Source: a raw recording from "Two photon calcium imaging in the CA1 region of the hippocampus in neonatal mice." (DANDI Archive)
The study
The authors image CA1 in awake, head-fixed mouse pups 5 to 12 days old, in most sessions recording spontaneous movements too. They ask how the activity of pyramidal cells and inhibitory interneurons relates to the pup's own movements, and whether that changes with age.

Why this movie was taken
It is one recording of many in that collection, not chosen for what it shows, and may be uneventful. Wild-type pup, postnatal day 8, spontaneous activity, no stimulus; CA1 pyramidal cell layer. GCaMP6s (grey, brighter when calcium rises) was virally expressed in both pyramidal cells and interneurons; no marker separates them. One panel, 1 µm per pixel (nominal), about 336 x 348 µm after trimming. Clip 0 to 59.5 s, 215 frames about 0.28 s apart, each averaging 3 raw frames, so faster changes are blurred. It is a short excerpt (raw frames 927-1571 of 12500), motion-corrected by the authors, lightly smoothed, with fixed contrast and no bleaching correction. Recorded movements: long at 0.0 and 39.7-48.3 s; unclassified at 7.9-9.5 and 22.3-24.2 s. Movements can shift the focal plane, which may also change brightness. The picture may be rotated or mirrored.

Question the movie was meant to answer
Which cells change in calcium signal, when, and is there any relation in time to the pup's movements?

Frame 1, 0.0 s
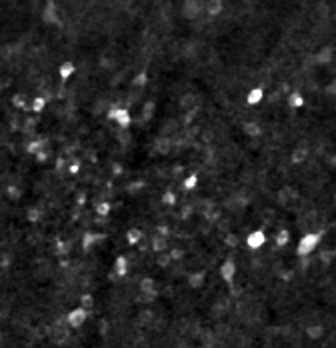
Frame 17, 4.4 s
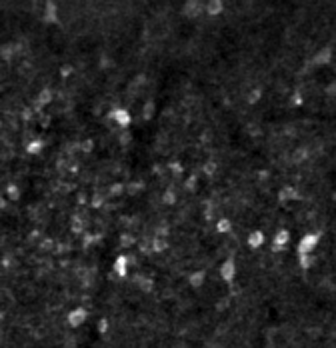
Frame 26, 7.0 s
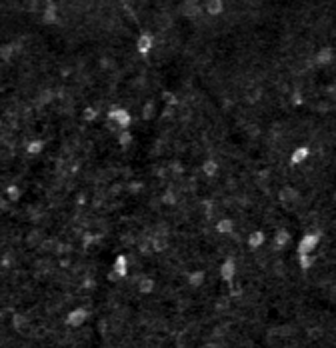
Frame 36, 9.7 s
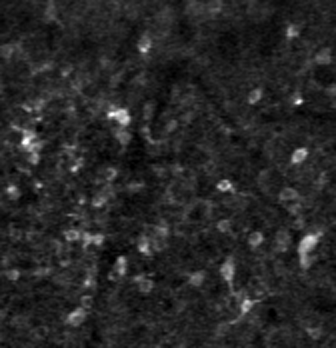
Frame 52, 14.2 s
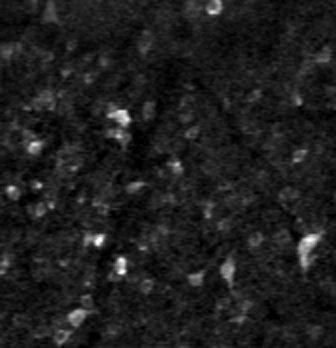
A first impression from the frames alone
A dispersed set of about five neurons bright at the start is bright together again at 24-27 s, around the end of a later movement. Seen: at 0.0-1.7 s the upper-left compact soma, upper-right oval, its small right-hand neighbour, a central soma and a left-half ring stand out. The same positions stand out again at 24.2-27.0 s, after being dim or weak at most times between, and most then fade in place. They are tens to hundreds of µm apart, so one local plane change or one bright neighbour does not easily explain all of them. Both appearances fall during or just after a marked movement. Inference: a recurring assembly, perhaps sharing input or linked to a movement or body part. The notes treat these onsets as isolated. Match is incomplete: the saturated round cell beside the tapering neuron at 0 s does not take part at 27 s, and the first onset lies before the clip. The small right-hand soma is visible at many times, so it is weak evidence.

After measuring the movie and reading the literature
The same four cells light up together twice
In a mouse pup's hippocampus, four well-separated nerve cells that were bright together when the clip began went dark and then lit up together again about 25 seconds later, near the end of a body movement, although one minute of recording cannot show whether they form a lasting group.

Whether these cells form a stable group cannot be tested in this one-minute excerpt, and the longest movement speaks against reliable recruitment: at its end none of the four cells rises.

What is seen is firm. Four of the five named CA1 neurons in this P8 pup are bright together as the clip opens, fade with half-times of about 2 s, go dark, and light up again with half-rises at 24.2-25.0 s, around the end of the 22.3-24.2 s movement. They lie 91-191 µm apart and keep the same outlines. The fifth cell has its own timing and is not a member. Two of the four, weakly a third, also rise near 10 s, just after another movement.

The excerpt cuts off the first onset. Averaging three raw frames blurs order within about 0.3 s but cannot create two events 25 s apart. Drift is about 0.1 pixel or less. Focus is the serious artefact: tissue texture is most like the opening at 25-28 s, but it is almost as similar at 18 s, when all four are dark.

Without picking cells by eye, 7 of 13 initially bright ROIs had onsets at 22-27 s, 2.6 expected (p about 0.05 after correction), and 6 did not. The 0 s pattern recurs at 26.7 s beyond shifted traces (0 of 300), but a few cells carry it: without the four it is gone. Only 1 of the 13 joins the largest burst, at 32.5-36.5 s, which has no recorded movement.

Timing favours movement. Of the four cells' rise after 6 s, 79% falls in or just after movements that fill 29% of the time (p=0.016), from two of three movements. Across 154 ROIs, three movement-time windows share more members than expected (36 against 25.1; 0 of 600), though one of the three pairs does not on its own, and the windows were chosen afterwards. Over all window pairs, 4 of 55 pass 0.05, near chance. Depth also differs at 33-36 s, so that comparison is not clean.

I infer partial re-recruitment of overlapping cells by activity around some movements; cause and cell type are untested. In other pups, patterns recur in four of five movies by a lenient test, not in the other P8 pup.

The source paper reports bursts and more activity after movement before P9, but in passages found does not ask whether the same cells return. PMC9762703 already describes recurring motifs in neonatal CA1. What remains is one P8 example with movement timing.

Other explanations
(1) Chance overlap of active cells in two bursts, about 20%: corrected p is about 0.05, cells picked by eye, 6 of 13 initial cells do not return. Against: retained correlation and pattern recurrence.
(2) Stable movement-linked assembly sharing one input or body part, about 20% (a stronger form of the best explanation, overlapping it). For: a check counts above. Against: 0 of 4 respond at the 48.3 s end, UL and UR do not rise in that movement, 2-3 events only.
(3) Return of the focal plane, about 7%. For: texture away from active cells is most like 0 s at 25.6-28.1 s (r 0.82-0.86). Against: at 18.1 s it is nearly as similar (0.79-0.84) while 4 of 4 cells are dark. A small depth difference is not excluded. Texture is least like 0 s at 33-36 s (0.50-0.66) and low at 43 s (0.50-0.57), so the lack of shared cells in the 32.5-36.5 s burst may be partly a depth effect, and similarly the absence at 40-48 s.
(4) Different overlapping cells, below 5%: outlines match.
(5) Neuropil, clipping or repeated frames, below 2%: local background removed, no identical consecutive frames.

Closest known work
Nearest, opened in passages: PMC9762703, two-photon CA1 in neonatal mice, tests recurring activation patterns ('motifs') against surrogates at P3-4, P10-12 and P17-19 (5.9, 2.5 and 7.0 per field). Same: recurring sets of active cells in neonatal CA1. Differs: no P8 group, mostly under nitrous oxide, motifs not tied to movements in passages read. Left as new: one example at P8, unanaesthetised, of four identified cells with timing relative to movements.
PMC9363116 (source, opened): movement-linked population activity at P8; no recurring cell identity in passages read.
PMC7438055 (opened in passages): recurring assemblies in developing barrel cortex, re-analysing published data; different region.
PMC10217913 (abstract only): somatosensory stimulation evokes early sharp waves in neonatal rat hippocampus; no cell identity.
PMC7486410 (abstract only): early-born GABA hub cells in CA1; a possible class, untested.

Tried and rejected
First recurrence null was wrong: circular shifts made first and last frames neighbours, giving a null near 0.98; replaced in a check by excluding wrap-around lags. A first rerun failed with an index error. One paper was opened under a mistyped id and is irrelevant. Focal-plane return looked favourable until the 18 s control. The fifth leave-out in a check took a neighbouring ROI at (298,88), so that row is uninformative. Fifth cell rejected as a member. A central cell at (169,196), bright at 0 s, fires alone at about 19.5 s and is excluded. Wider assembly beyond the few cells: not supported. Reliable recruitment by every movement: rejected, 0 of 4 at the 48.3 s end.

